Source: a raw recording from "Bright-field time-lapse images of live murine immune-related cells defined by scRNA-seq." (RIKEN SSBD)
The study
The depositors filmed single live mouse cells without labels, then isolated each with an automated cell picker and assigned its type by single-cell RNA sequencing. One set covers three cell lines (T cell, leukemia, hematopoietic progenitor); the other covers primary peripheral blood mononuclear cells (CD4+ T, CD8+ T and B cells).

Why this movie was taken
It is one recording of many in a collection pairing bright-field movies with sequencing-defined cell types, and was not chosen for any particular event. It shows one primary blood B cell. Greyscale transmitted light, Nikon Ti2-E inverted microscope, 20x objective, one focal plane; brightness is optical contrast and depends on focus, not a reporter. 30 frames, 1 min apart, 0 to 29 min. The field is a 32 x 32 µm crop, enlarged 4x (bicubic) to 400 x 400 px (0.08 µm per pixel), with fixed contrast and no frames dropped or averaged. The crop appears to be re-centred on the cell (inferred), so travel across the dish cannot be read. No treatment, stimulus or control is recorded; medium, temperature and substrate are unknown.

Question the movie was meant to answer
What do the outline, size, internal contrast and surroundings of this cell look like over 29 min, and do they change?

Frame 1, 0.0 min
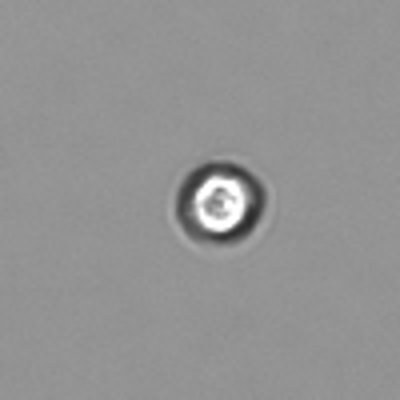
This is a single primary mouse B cell from blood, a lymphocyte that normally circulates in a resting state, carrying surface B-cell receptors and waiting for antigen. In such cells a compact, chromatin-dense nucleus fills most of the volume, with only a thin rim of cytoplasm holding a few mitochondria. Beneath the membrane, cortical actin and myosin, linked to the membrane by ezrin-family proteins, keep the cell round. Activation or migration would locally loosen that cortex, allowing spreading, ruffles or a leading edge with a trailing uropod; growth into a blast takes many hours. The recording asks whether this cell's form changes over 29 minutes without any recorded stimulus, and its B-cell identity comes from later sequencing, not from its appearance.

At the start the cell is rounded and unpolarised, though one frame cannot show whether it is quiescent. It is about 7 µm across, as expected for a small resting lymphocyte, and its nearly circular outline has only a slight corner on one side, with no clear protrusion or bleb. The smooth, unbroken edge suggests an intact membrane, though viability is untested. The bright centre is mostly the round cell acting as a lens, so neither it nor the mottling inside can be read as the nucleus. No neighbouring cell lies within the field to offer contact signals.

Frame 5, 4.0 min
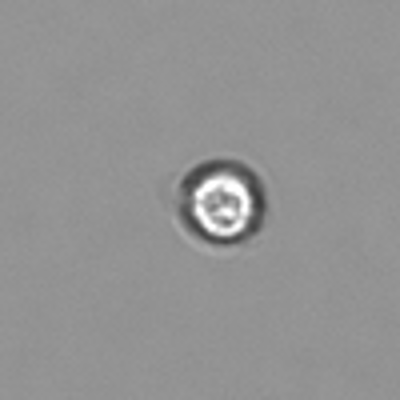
The B cell is not mechanically passive: it briefly gave up its round shape and regained it within about two minutes. It stayed round through 2 min, although its interior became uneven on one side. At 3 min it was elongated, roughly 9 by 6 µm, with a clear rounded cap at one end, on the side that had become uneven, and a faint, irregular, probably thin protrusion at the other. By 4 min it was round again at about its original 7 µm, except for a small break in its rim with a faint veil reaching about 1 µm outside, probably a remnant of the disturbance or a new small ruffle.

That speed fits cortical remodelling, not growth. Probably actin assembly or a local weakening of the cortex let one end extend, and actomyosin tension then pulled the cell back. The two unlike ends suggest brief polarity, but one frame cannot say which was the front, or whether the cap was a bleb. Tipping of an already elongated cell, or fluid disturbance, could also contribute. A resting lymphocyte can deform like this, so it does not show antigen activation.

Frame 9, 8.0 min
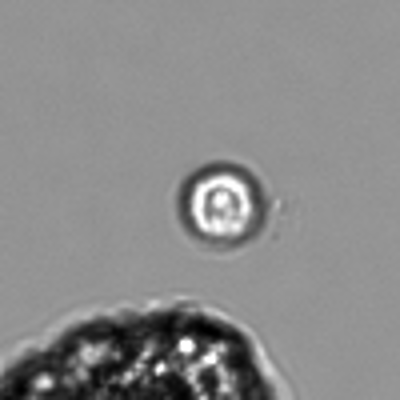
The B cell has held its round form, staying near 7 µm with no renewed cap or leading edge through 8 min, so the elongation at 3 min was not the start of sustained polarity. Its cortex is probably back under even tension. The mottling inside rearranges every minute, which could be organelle movement, rolling or a focus shift.

The cell's surroundings did change. A large, granular body entered at 7 min, and by 8 min its edge lies about 5 µm from the cell. Between those frames it and a small particle shifted together by about 4.6 µm, and the particle had shifted about 11 µm in the minute before. Because the view follows the cell, the simplest reading is that the B cell travelled past objects fixed to the dish. The particle now lies within about 1 µm of the cell's rim without any visible response. Such travel without a visible leading edge or uropod fits drift or rolling of a weakly attached cell, but its speed alone does not exclude crawling. The large body could be debris, a clump or a dead cell; no contact or response is visible.

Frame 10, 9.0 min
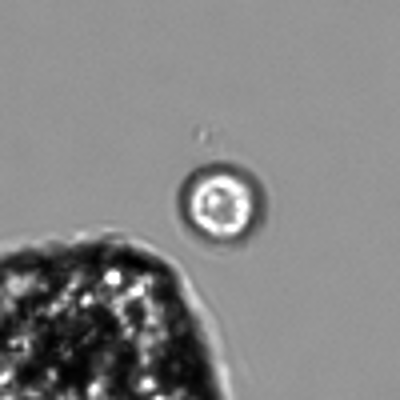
The B cell is still being displaced relative to its surroundings while keeping the form of a round, unpolarised lymphocyte. The large body and the small particle shifted together by about 8 µm in this minute, without visible rotation, which supports both being fixed to the dish while the cell moved. The cell left the particle behind without dragging or capturing it, and now sits about 2–3 µm from the body's edge, yet its outline stays near 7 µm wide, with no protrusion or flattening toward it.

Probably the cell is weakly attached and carried by fluid, with cortical tension keeping it round. The speed itself would not be unusual for crawling, since naive B cells in mouse lymph-node follicles average about 8 µm per minute (PMC9627044). The missing leading edge and uropod are the stronger evidence, though a shape change between frames could be missed.

The body's granules kept the same arrangement, which fits debris or a dead cell better than active cytoplasm, without proving it.

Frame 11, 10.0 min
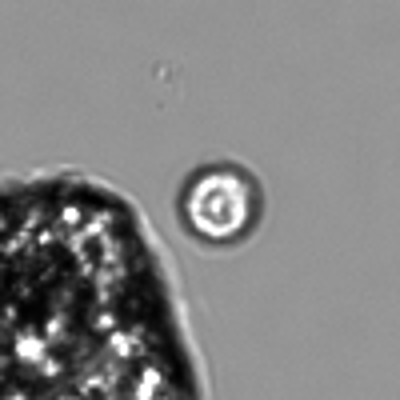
The B cell travelled along the flank of the large body rather than toward it, still as a round, unpolarised lymphocyte about 7 µm across. The body and the small particle both shifted by about 6 µm in the same direction, so the cell moved by that amount relative to them. Its path ran nearly parallel to the body's edge, leaving the gap at about 2 µm.

Skirting the body without closing on it gives no sign of attraction or adhesion. Fluid carrying a weakly attached cell around an obstacle would probably produce this path, although crawling between frames remains possible. With no leading edge or uropod visible, cortical tension apparently still holds the cell round. Its internal mottling changed again, no more than in earlier minutes, so it is not evidence of a new response.

The body's granules again moved as a rigid pattern, further weakening the idea of an active cell.

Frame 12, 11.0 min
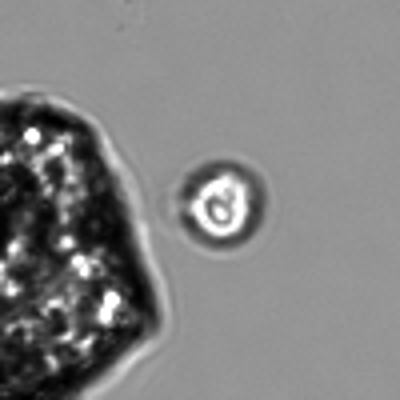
The B cell kept travelling past the large body without engaging it, but its outline is no longer uniformly smooth. The body's granules and the small particle shifted together by about 7 µm, so the cell moved that far relative to them. Its path diverged slightly from the body's edge, widening the gap to about 3 µm, which further argues against attraction or adhesion.

The cell remains about 7 µm across, yet its dark rim is now interrupted on the side facing the body, with a faint patch just outside. A similar break with a faint veil was present at 4 min, when no body lay near, so the body need not have caused it. This could be a small membrane protrusion or bleb where the cortex has locally loosened, or only a change in tilt or focus. It lies on the flank, slightly toward the rear, so it is not an obvious leading edge, and one frame cannot establish it as a uropod. Passive transport remains plausible, although the cell is no longer clearly unpolarised.

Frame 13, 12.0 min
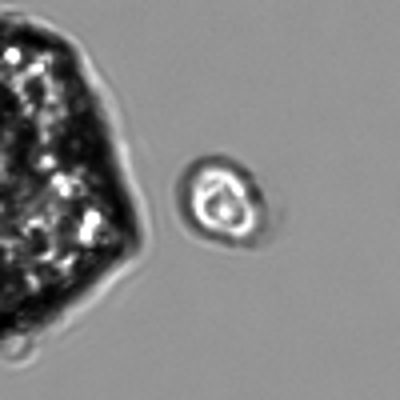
The B cell has become polarised again, now with its broad, rounded end behind and a thin extension toward the front. It lengthened from a circle about 7 µm across to an oval about 8.5 by 6.5 µm. A faint, sheet-like veil extends from its narrower end, on the side away from the large body. The body's granules shifted rigidly by about 6.5 µm, so the cell moved that far past them, and the veil points within roughly 45° of its travel.

Probably branched actin is pushing out a thin lamella, with actomyosin tension rounding the opposite end. This resembles the 3 min shape, making an intermittent protrusive cycle more plausible than fluid disturbance alone. The cell may be crawling, but it was already travelling roughly this way, at 5–8 µm per minute, for four minutes before the veil appeared, so the lamella did not start the movement and drift still fits; tilt remains possible. The interrupted rim at 11 min has closed, so it was not a lasting uropod.

The gap to the body stays near 3 µm, with no sign of contact.

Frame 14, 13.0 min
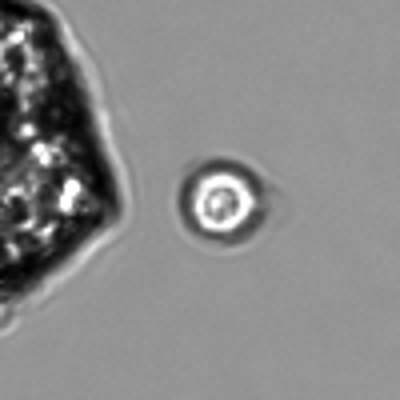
The B cell has pulled its body back to a circle about 7 µm across but kept its thin protrusion. The veil seen at 12 min persists at the same end as a faint, tapered fan reaching about 2 µm beyond the dark rim. A veil that outlasts the oval shape is harder to explain by tilting of an elongated cell, so a real lamella is more likely, probably held out by branched actin while actomyosin tension rounds the rest.

The cell also slowed. The body's granules shifted rigidly by only about 3 µm, roughly half the previous minute's displacement. The veil now points about 55° away from that travel, so it does not simply lead the cell; it may be exploring or starting a turn, while fluid still contributes to the movement. Crawling therefore remains possible but unproven. The gap to the body has widened to about 4 µm, again without sign of attachment.

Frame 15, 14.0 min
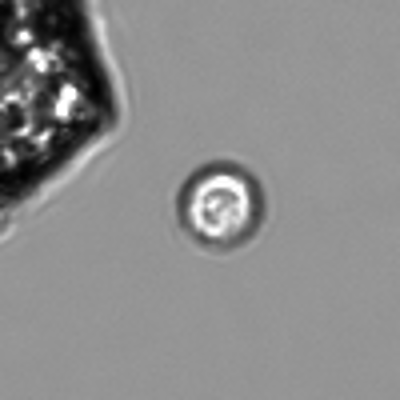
The B cell has withdrawn its thin protrusion and is again a round lymphocyte about 7 µm across, with a continuous rim where the fan had been. The veil was visible in only two frames, so it was a short-lived extension that never became a stable leading edge. Probably its branched actin disassembled while cortical tension drew the membrane back, though a thin remnant could lie out of focus.

The cell travelled faster without it. The body's granules shifted rigidly by about 7.5 µm, more than twice the previous minute's displacement, and the cell's path ran nearly at right angles to where the veil had pointed. The lamella was therefore probably not pulling the cell, and passive drift of a weakly held cell is the simpler reading. A new protrusion between frames remains possible.

The cell has now passed the body's corner, and the gap has opened to roughly 6–7 µm, still without sign of adhesion.

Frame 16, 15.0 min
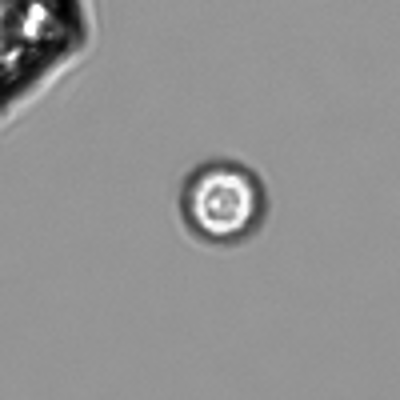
The B cell is leaving the large body behind while holding the round, unpolarised form it regained at 14 min, completing a long and nearly straight run. The body's granules shifted rigidly by about 7 µm, close to the previous minute. Since 6 min the cell has covered about 61 µm along its track and ended about 59 µm from where it started, averaging nearly 7 µm per minute. It did not turn to follow the body's next edge, and the gap roughly doubled to about 12–13 µm. The cell therefore shows no sign of retention or attraction, and its earlier course alongside the body was probably incidental.

The cell stays about 7 µm across with an unbroken rim and no visible veil or uropod, consistent with evenly tensioned cortical actomyosin. A steady direction kept through a round form, a sideways veil and a round form again favours weakly attached drift in a steady flow, although persistent crawling between frames, or with protrusions out of focus, remains possible.

The cell's interior looks more symmetric, with its bright ring now nearly complete. This probably reflects a small roll or focus change rather than organelle reorganisation.

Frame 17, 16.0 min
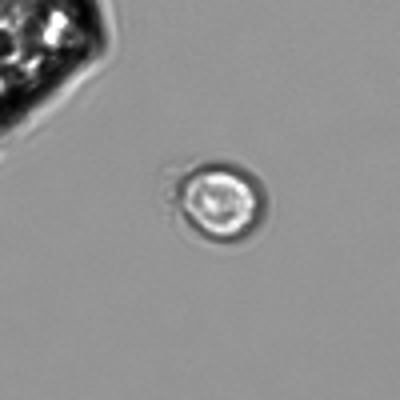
The B cell has become polarised again as its long run stopped, putting out a new thin protrusion on the side facing the large body. A faint, uneven veil, absent at 15 min, reaches about 1–1.5 µm beyond the rim there. The cell has become slightly oval, about 7.5 by 6.4 µm, narrowing toward that side with its rounder end opposite. Probably branched actin is pushing out a small lamella or ruffle while cortical tension rounds the rear.

The body's granules shifted rigidly by only about 2 µm, in a roughly opposite sense to the previous minute, so the cell slowed sharply and moved back, narrowing the gap to about 11–12 µm. The veil points within roughly 15° of this travel, the best match so far between protrusion and movement, so a slow crawling step is plausible. The distance is small, however: thermal motion alone would be expected to move an unattached sphere of this size, close to the dish, by roughly 2 µm in a minute. Fluctuating flow also remains possible, and one minute cannot show attraction to the body.

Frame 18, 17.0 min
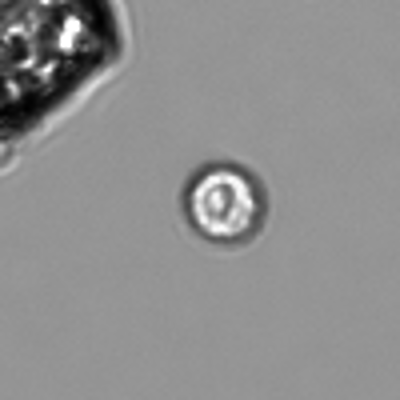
The B cell has taken in its small lamella and become a round lymphocyte again, about 7 µm across with an unbroken rim. The veil facing the large body lasted for one frame only, fitting the earlier pattern of brief protrusions that cortical tension soon reverses.

The cell also kept moving the way the veil had pointed, but only by about 1.3 µm relative to the body's granules, leaving a gap of about 11 µm. Its front rim advanced slightly less than its rear, into much of the space the veil had occupied. A short crawling step would look like this, with branched actin extending and gripping and actomyosin then bringing the cell body forward. But adhesion cannot be seen, and a shift this small is also what slackening flow or thermal motion could produce, so the step is not established.

The small, rounded bump beside the body was already partly in view and shifted with it, so it is not a new outgrowth. Two slow minutes toward the body do not establish attraction.

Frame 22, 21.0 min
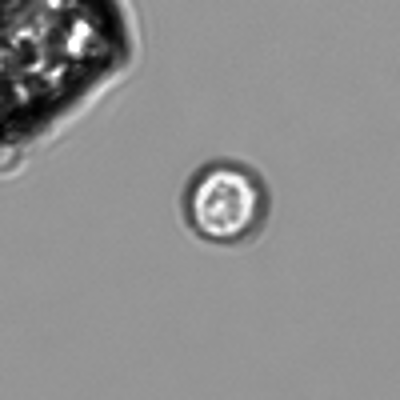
The B cell has come almost to rest and remains a round lymphocyte about 7 µm across. After moving up to 11 µm per minute earlier, it shifted by less than about 1 µm in each of these four minutes, back and forth, ending only about 0.5 µm nearer the large body, with a gap still around 10–11 µm. Slackened flow alone would not explain such stillness, because thermal motion should move a free cell of this size near the dish by roughly 2 µm in a minute. Weak contacts with the dish therefore probably hold it now. The absence of spreading argues against strong adhesion.

Its cortex probably stays under tension with only small local fluctuations: the rim looks slightly uneven away from the body at 19 min and has a faint corner toward it at 20 min, but neither becomes a lamella. Inside, the mottling resolves into a more complete bright ring by 20–21 min, which a slight roll or focus change could produce.

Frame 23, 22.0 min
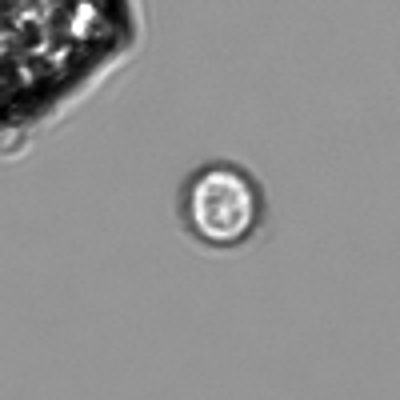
The B cell has shifted again after its pause, so whatever held it nearly still was loose or temporary. The body's granules and its attached bump moved rigidly together, which puts the cell's displacement at about 1.5–2 µm. That exceeds the back-and-forth of the previous four minutes but falls well short of the earlier 6–8 µm per minute. Its path ran obliquely, partly along the body's facing edge and partly away from it, widening the gap by about 1 µm and again giving no sign of attraction.

The cell remains about 7 µm across, with no lamella or uropod. Its rim looks faintly blurred on two opposite flanks, and its bright inner ring is slightly more oval. Small cortical ruffles could cause this, but so could a slight roll or focus change, and neither flank clearly leads the movement. Weakly attached drift in fluctuating fluid remains the simpler reading; a small crawling step is possible.

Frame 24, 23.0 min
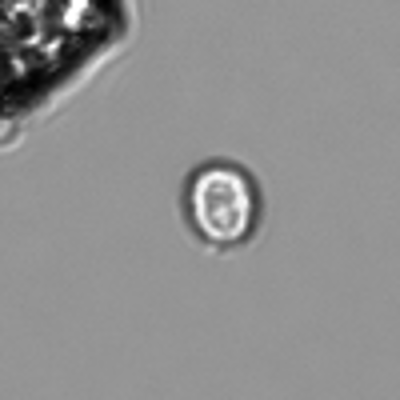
The B cell has become slightly oval and shows a small local disturbance at its narrower end, so its cortex is probably no longer evenly tensioned. It measures about 7.2 by 6.4 µm, against a near-circle of 7 µm a minute ago. At the narrower end, on a side away from the large body, its rim is thinned and uneven, with a small spot about 0.5 µm across just outside. This could be a tiny bleb where membrane has lifted from the cortex, or the start of an actin-driven ruffle. A slight tilt, or a particle touching the cell, could also explain it; one frame cannot decide.

The cell moved only about 1 µm away from the body, judged by the rigid shift of the body's granules, opening the gap to roughly 12 µm. That is barely above its earlier back-and-forth. The disturbed end points roughly 60° off this path, so it does not clearly lead the movement, and slow drift remains sufficient.

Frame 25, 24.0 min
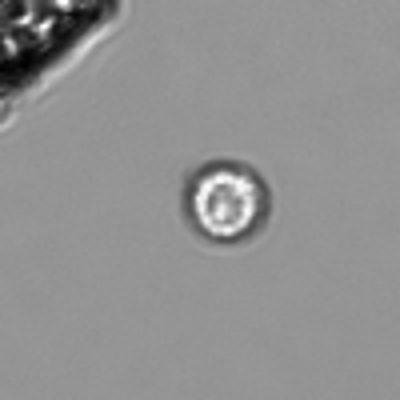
The B cell has returned to a circle about 7 µm across, so its cortical disturbance was as brief as its earlier protrusions. The narrower end has rounded out, and its rim is continuous where the small spot lay. Probably actomyosin tension pulled back a tiny bleb or ruffle; in other cells, blebs retract over about 1–2 minutes as a new cortex forms inside them and contracts (PMC4632591). However, the cell moved toward the spot, so a particle fixed to the dish could now be hidden beneath its edge, and loss of tilt would also restore the circle.

The cell shifted by about 1.7 µm, judged by the rigid movement of the granules and bump, almost directly away from the large body, and the gap grew to nearly 14 µm. The former spot pointed roughly 50° off this path, so again it did not lead. A faint corner on the trailing side facing the body is too slight to call a uropod. Slow, weakly attached drift remains sufficient, with no sign of attraction to the body.

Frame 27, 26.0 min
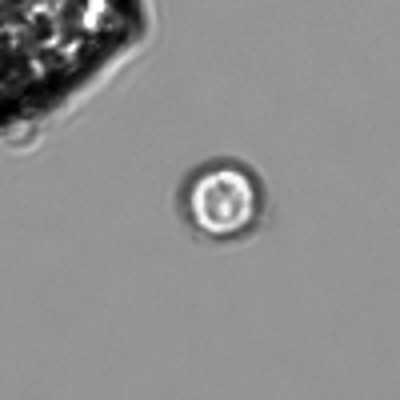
The B cell has reversed course and moved back toward the large body, without forming a front on that side. Judged by the rigid shift of the body's granules, it moved about 1.2 µm by 25 min and a further 2.3 µm by 26 min, narrowing the gap from nearly 14 to about 10.5 µm.

At 25 min the cell was slightly wider, about 7.4 by 6.9 µm, and its rim was broken and uneven on one flank away from the body. By 26 min it was round again at about 7 µm, with only faint specks outside the rim on the rear and one flank. Probably small ruffles or blebs formed there and were drawn back by cortical tension; specks at the rear could also be retraction fibres, or debris.

Because the disturbed side trailed, these protrusions did not lead the movement. Fluctuating fluid acting on a weakly attached cell remains the simpler explanation, and this reversal, like the one at 16 min, does not establish attraction.

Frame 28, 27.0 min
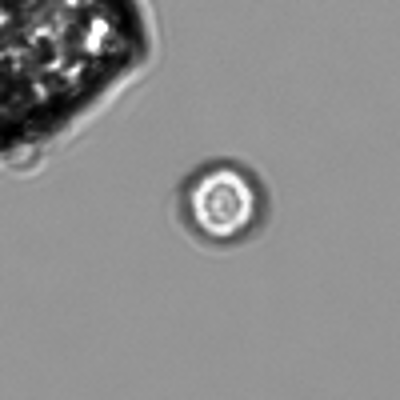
The B cell kept drifting toward the large body, its third minute in that direction, still as a round lymphocyte with no front. The body's granules and bump shifted rigidly, putting the cell's displacement at about 1.7 µm on a slightly oblique path and leaving a gap of about 9 µm. Slow fluid movement carrying a weakly attached cell would probably suffice. Crawling without a visible lamella remains possible, and three minutes do not establish attraction.

The faint specks at the cell's rear and flank have gone. Debris fixed to the dish should have been left behind with the body, yet none is visible there, which makes that explanation less likely. Small ruffles, blebs or short fibres probably withdrew under cortical tension, though a focus change could also hide them.

The rim is now continuous and only slightly wider, about 7.3 by 6.8 µm, within the earlier flicker. The interior's more complete ring again fits a slight roll or focus change.

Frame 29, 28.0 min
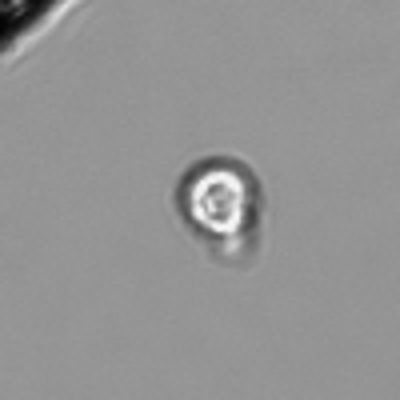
The B cell has abruptly polarised and reversed course, moving away from the large body with a new protrusion roughly toward its front. The main cell body stays round, about 7 µm wide, while a broad extension reaches about 2–2.5 µm beyond it on the side away from the body, bringing the total length to about 9 µm. The bright inner ring is drawn out toward this extension, so the cell's deformation probably involves more than a thin surface ruffle.

Actin assembly or a pressure-driven bleb could push the membrane out there, while cortical tension rounds the rest. The bright spot in it could be a thick fold or an organelle.

The body's edge and the few granules left in view receded together by about 7–8 µm, widening the gap to about 16 µm and weakening any idea of attraction. The protrusion points within roughly 15–30° of this movement, so crawling is possible. However, the cell has resumed almost exactly the heading and speed of its straight run at 6–15 min, when its veil, seen only at 12–13 min, did not lead it. A return of the same flow, releasing or stretching a weakly held cell, would therefore also explain the movement, and perhaps the deformation.

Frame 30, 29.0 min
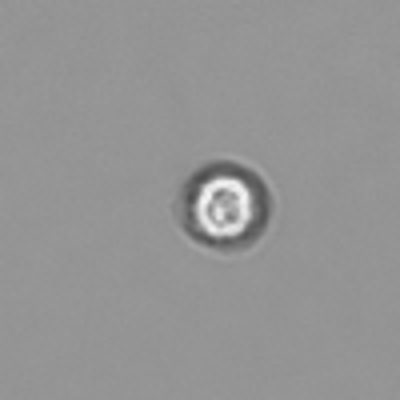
The B cell has taken back its large protrusion and ends the recording as it began, a round lymphocyte about 7 µm across. Its rim now closes where the extension stood, and the bright inner ring is nearly symmetric again. Probably actin disassembly and actomyosin tension withdrew the extension, although rolling could have turned it out of view. A faint fringe on one flank is no larger than earlier flicker.

The large body has left the field, so the cell moved at least about 4 µm relative to it, leaving a gap of roughly 20 µm or more. That is compatible with continued travel in the direction of the previous minute, but with no object left in view the heading cannot be measured, so crawling and drift remain unresolved.

Over 29 minutes the cell showed no lasting growth, spreading or stable front-rear polarity. Its cortex seems able to deform briefly and recover, with travel only loosely linked to protrusion; neither behaviour demonstrates antigen activation.

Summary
A blood B cell stays round because actomyosin tension beneath its membrane resists deformation; local actin assembly or cortical weakening lets the membrane push out briefly. That mechanism is known from other work and was not imaged here. This cell began and ended as a circle about 7 µm across, but was not mechanically passive. It elongated at 3 min and was round by 4 min, had a small break in its rim with a faint patch outside at 4 and 11 min, extended a thin veil at 12–13 min and a smaller one at 16 min, showed minor edge irregularities at 23 and 25–26 min, and put out a larger protrusion at 28 min, gone by 29 min. Each was lost within one or two minutes, probably by cortical retraction.

From 7 min a large granular body came into view. The cell made a nearly straight run past it from 6 to 15 min, about 59 µm at 3–11 µm per minute, coming within about 2–3 µm at 9–10 min. It moved back slowly at 16–17 min, almost stopped at 18–21 min, drifted away and then back toward the body by 27 min, and at 28 min left again along nearly its original heading. Crawling and drift could not be separated.

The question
Partly answered. The outline is mostly circular and changes briefly but reversibly: 0 and 29 min show the round form, 16 and 23 min the oval form with edge irregularities, and 3, 12–13 and 28 min the strongest changes. Size shows no lasting change: the outlined area stays at 38–42 µm², about 7 µm across, with temporary lengthening to 8.5–9 µm; volume cannot be measured in one plane. Internal contrast keeps changing, from a filled bright centre to a more complete ring, but rolling and focus prevent reading this as nuclear or organelle change. The surroundings clearly change, empty at 0 and 29 min and holding the body at 11, 16 and 23 min, most likely because the followed cell travelled.

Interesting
1. The cell made repeated, short-lived protrusions without recorded stimulation. This could be basal actin activity, blebbing or a failure to stabilise a front. Three other blood B cells of the same collection range from almost always round, through brief edge spikes, to nearly continuous bulging, so such activity is neither universal nor imposed by the recording. I am fairly confident that the shape changed, but unsure of the mechanism. Imaging every few seconds with actin and membrane labels, with Arp2/3 or myosin II inhibited, would separate these.

2. Travel and protrusion were only loosely linked. The 6–15 min run was straight and fast, mostly without a visible protrusion, and the 28 min movement resumed its heading, which suggests an outside push such as flow; protrusions nevertheless matched the direction at 16 and 28 min. The near-stillness at 18–21 min, below the thermal motion expected of a free cell, suggests weak contacts. Intermittently tethered drift with occasional crawling could explain this, with low to moderate confidence. Tracer beads, neighbouring cells and the uncropped field would reveal flow; an integrin-ligand-coated dish would test adhesion.

3. The cell passed close to the granular body without visible contact or lasting retention. The body's rigid granule pattern suggests debris or a dead cell, moderately surely. Viability and DNA dyes would identify it; many tracked cells would show whether B cells ignore it.

